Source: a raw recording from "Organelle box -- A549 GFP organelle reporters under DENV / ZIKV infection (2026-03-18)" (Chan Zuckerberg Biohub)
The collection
Live A549 human lung adenocarcinoma cells, each well carrying one GFP-tagged organelle marker, were imaged every 6 h as two uninfected replicate wells, a dengue-infected well and a Zika-infected well, to follow organelles over time under infection. With this marker there are 9 dengue fields (well C6), 9 Zika fields (D6) and 18 uninfected fields (A6, B6). Nobody chose this field for what it shows, and it may be uneventful.
This movie: one field of dengue well C6. Left, GFP-tagged RAB11A, a marker for recycling endosomes, as a maximum projection that may not span the cells' whole depth; gamma 0.7, fixed contrast, brightest parts can saturate. Right, label-free phase reconstructed from brightfield, one plane. Scale 0.353 µm per pixel. Only 4 frames, at 0, 6, 12 and 18 h after the first; filming began a few hours after virus was added, dose not given. No channel reports which cells are infected. Cells can move, divide or detach unseen between frames. Bleaching, drift and focus are not corrected. Fields of one well may overlap and are not independent replicates.

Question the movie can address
Do the RAB11A signal, cell shape or cell number change over 18 h in a dengue-exposed well, and how does this compare with uninfected and Zika wells?

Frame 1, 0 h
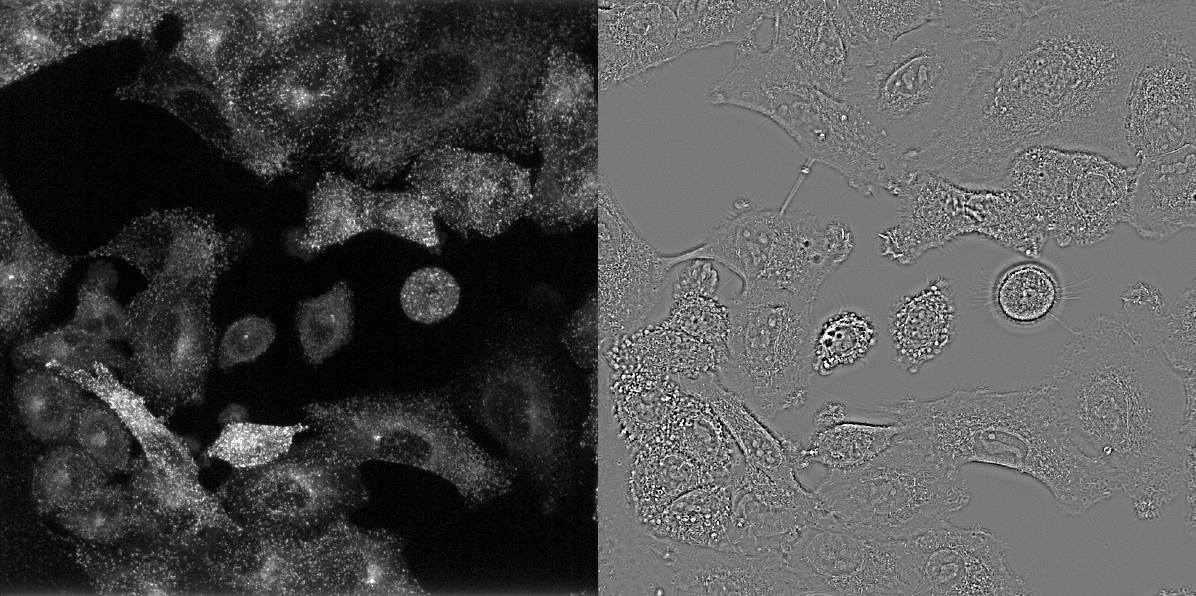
A549 cells, an epithelial line from a lung tumour, are using RAB11A to return internalised receptors and membrane to their surface. RAB11A is a small GTPase that sits on recycling endosomes. In other work these gather around the centrosome and send carriers out along microtubules to the plasma membrane. Dengue enters by endocytosis and replicates on ER membranes, and RAB11 has been linked to the export of new flavivirus particles, so infection could plausibly shift this compartment. No channel shows which cells are infected.

A few hours after virus was added, most cells look well attached, forming a broken monolayer around open gaps. RAB11A marks many fine puncta that reach the cell edges, and several cells also have a brighter cluster beside the nucleus, probably the pericentrosomal recycling compartment. Two narrow cells at the lower left are far brighter than their neighbours, which could mean more tagged protein or simply thicker cells.

One cell has rounded into a smooth sphere held by radiating retraction fibres and its puncta are spread throughout, most likely because it is in mitosis. Two small, isolated cells are compact and coarse in phase, with dim, diffuse signal and a small central focus. They may be stressed or poorly spread, but a single frame cannot tie that to dengue.

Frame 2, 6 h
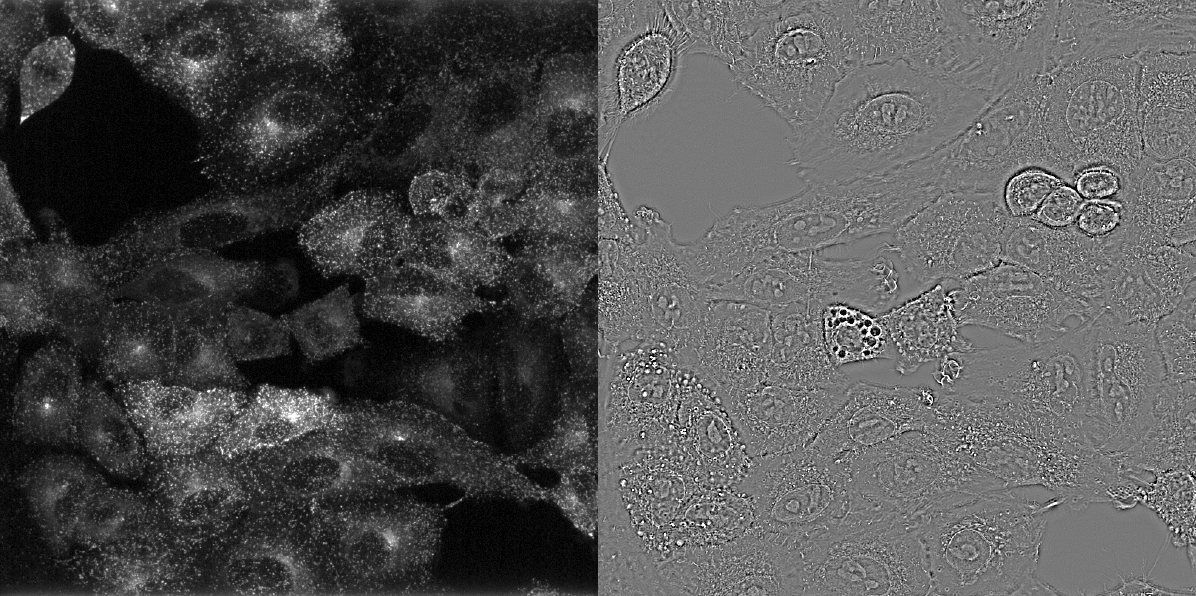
The monolayer is closing, but unevenly. Cells have flattened into the central gap until only slivers remain, and cover has risen from about 80 to 90% of the field. The upper-left gap has shrunk by only about a fifth, and a space of roughly 1,000 µm² remains at the lower right. This is the spreading and growth expected of healthy A549 cells, and nothing here is specific to dengue.

Beside the upper-left gap, one cell has contracted into a spindle on retraction fibres, with RAB11A concentrated in its tapered tip. It may be rounding for mitosis or pulling in a tail.

The two very bright cells have widened and now concentrate RAB11A beside the nucleus, so higher expression probably explains more of their brightness than thickness does. The two small cells have spread into polygons that touch, so both can attach. One, however, is filling with sharp-edged inclusions up to nearly 3 µm wide, where only a few stood at 0 h. They look less dense than the cytoplasm, so fluid-filled vacuoles are likelier than lipid, and the cell is probably stressed even while spreading.

The mitotic-looking sphere is gone from its place, and six hours is too long to trace its daughters. Four small rounded cells now sit where a granular patch held two nuclei at 0 h, so they look like two pairs from recent divisions. Puncta and perinuclear clusters persist in most cells, so the recycling compartment shows no general collapse.

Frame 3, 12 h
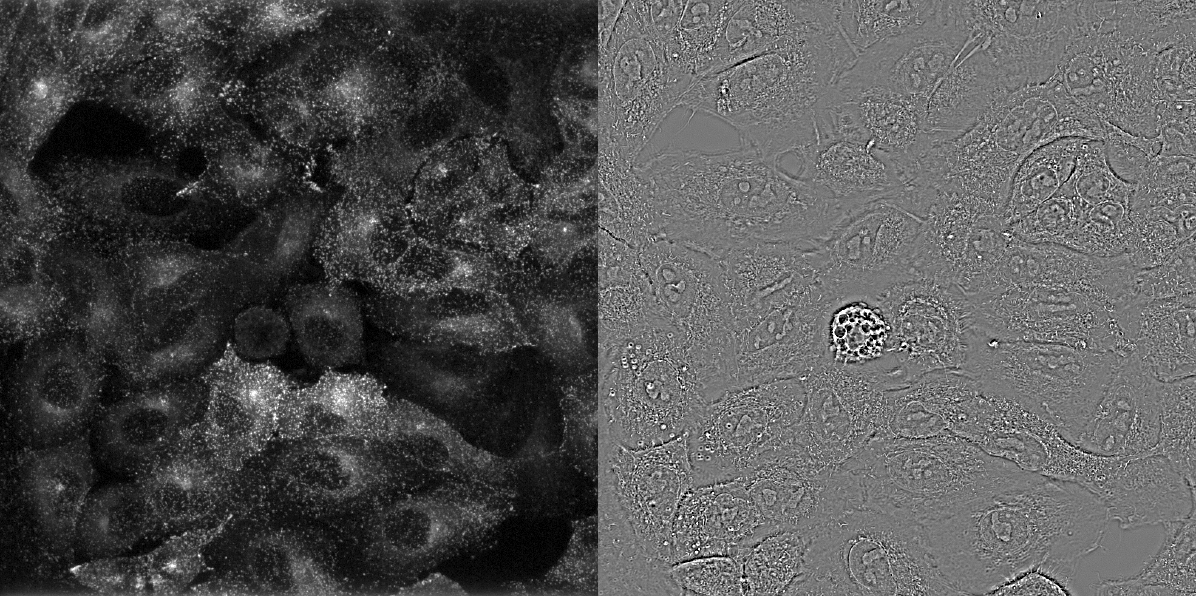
The cells keep spreading and the monolayer is nearly closed, with only a remnant of the upper left gap and the lower right space left. Most of the upper-left gap filled in this interval. The four rounded cells in the upper right now lie flat as a tight group of four, each with its own nucleus, which supports recent division.

The two small cells have diverged. One has spread further and now has a ring of RAB11A around its nucleus, so it was probably just slow to attach. The other has rounded up, packed with inclusions, and its RAB11A is dim and diffuse, having lost the faint focus it still had at 6 h. It is probably stressed or dying, but its inclusions were there from 0 h and one cell cannot implicate dengue.

Beside the closing gap, RAB11A gathers at two tapered cell tips. The contracted cell at 6 h had the same enrichment, which makes retracting tails somewhat likelier than advancing protrusions. Elsewhere puncta and perinuclear clusters persist, and the two bright cells keep their sharp central foci, so recycling shows no field-wide reorganisation.

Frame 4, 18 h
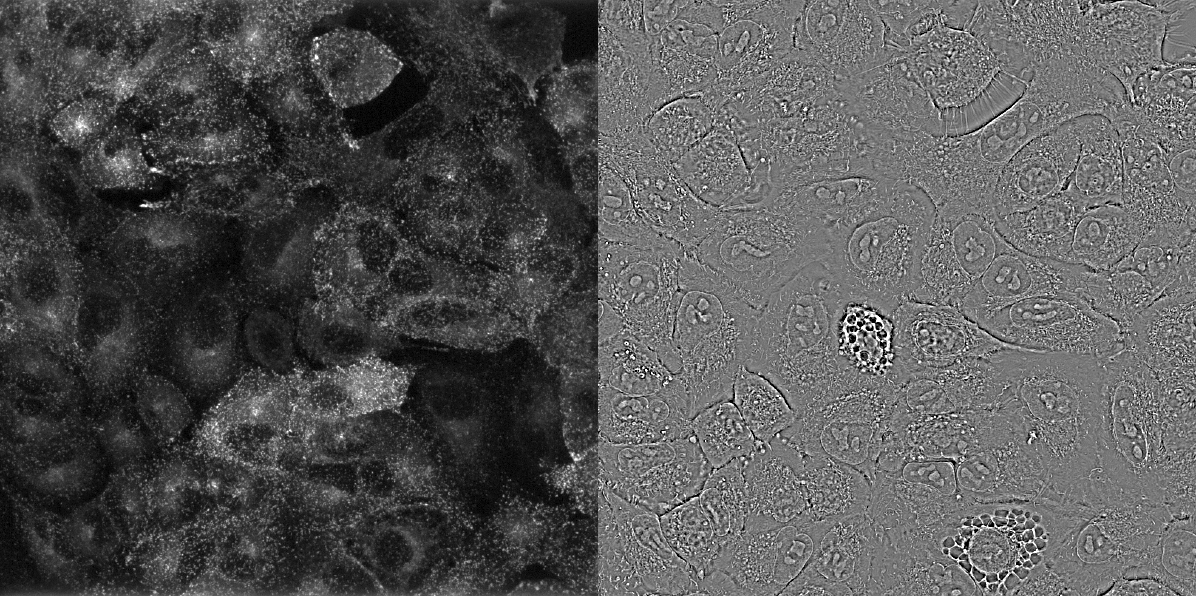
A second cell, in the lower right, now has large vacuoles packed like foam around its nucleus. It is probably the cell that lay almost at this spot at 12 h, with a similar round nucleus and only granular cytoplasm. RAB11A still rings its nucleus but does not clearly outline the vacuoles, so they are probably not enlarged recycling endosomes. They could be swollen ER or macropinosomes. In other work Zika induces ER-derived vacuoles like these (PMC6971992), but two cells here cannot implicate dengue. The first vacuolated cell holds more vacuoles, though its largest are no wider than at 12 h. Its RAB11A stays dim and diffuse and its oval body still attached, so it is stressed but not clearly dying.

Elsewhere the sheet keeps filling, and the upper-left gap has narrowed to a slit flanked by RAB11A-rich tips. Near the top, one cell has pulled back on retraction fibres, opening a new gap; this may be contraction or early mitotic rounding. Two small, adjoining polygonal cells look newly divided.

The two very bright cells still gather RAB11A beside the nucleus, but these foci are about a quarter dimmer and more diffuse, through dispersal or a focus shift. Most cells keep puncta, and RAB11A per covered area is close to its 0 h level, so no field-wide collapse is evident; attributing anything to dengue needs the uninfected and Zika wells.

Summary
RAB11A works on recycling endosomes, which return internalised receptors and membrane to the cell surface. In other work these endosomes gather near the centrosome and send carriers outward along microtubules. Here most A549 cells kept that layout from 0 to 18 h, with scattered puncta and, in many cells, a cluster beside the nucleus.

Meanwhile the cells spread and divided. At 0 h they covered about 80% of the field, with wide gaps and one mitotic-looking sphere. By 6 h the central gap had mostly filled and four small rounded cells had appeared, but the upper-left gap had barely shrunk. It closed mainly by 12 h, when the four lay flat and the sheet was nearly complete. At 18 h it was denser still, although one cell had pulled back on retraction fibres and opened a new gap.

Two cells departed from this pattern. One had a few vacuole-like inclusions at 0 h, many by 6 h, and rounded up by 12 h as its RAB11A focus vanished. Another was surrounded by vacuoles only at 18 h. Two bright cells formed sharp central foci by 6 h, which were weaker and more diffuse at 18 h.

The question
Within this field, cell shape and cover clearly change, and number appears to rise: nuclei distinguishable by eye go from roughly 35 to more than 50, although cells can cross the field edge. RAB11A is rearranged in individual cells, but its mean level per covered area and its puncta density stay within about 12% of their 0 h values; smaller changes cannot be separated from bleaching, focus or cell thickness.

For comparison, one other dengue field, two uninfected and two Zika fields were checked. Uninfected sheets also close, from about 74–80% to nearly full cover, and RAB11A level and puncta density change little in every field, falling by at most about 16%. No RAB11A, growth or spreading effect of dengue is therefore evident. Cells packed with vacuoles, as here, were not found in the two uninfected fields or the other dengue field. Both Zika fields hold vacuolated or fragmented bodies with little RAB11A by 12 to 18 h, probably dying cells. With so few fields, and one of the two cells already vacuolated at 0 h, this cannot be attributed to dengue.

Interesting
First, large vacuoles surround the nucleus of one cell by 18 h, and RAB11A does not clearly outline them. They could be swollen ER, macropinosomes or late endosomes. I am confident of the vacuoles but not of their identity or cause. ER and LAMP1 markers, dextran uptake and dengue NS3 staining would help, with counts in every well.

Second, several cells at the left carry many coarse, refractile granules at 0 and 6 h, and fewer are evident there by 12 to 18 h. These might be lipid droplets being consumed, which dengue promotes in other work (PMC3185800), but flattening, focus or cell movement could also explain it, and granule-laden cells occur in uninfected fields too. My confidence is low. BODIPY staining with faster imaging, with and without virus, would test it.

Third, RAB11A collects at tapered tips beside gaps from 6 h onward, first in a cell contracting on retraction fibres. It might accumulate in retracting tails or supply protrusions. The enrichment is fairly clear and also occurs in uninfected wells, so it is probably ordinary A549 behaviour; its role is not known. Minute-scale imaging with a membrane marker, plus RAB11A knockdown during gap closure, would distinguish these.

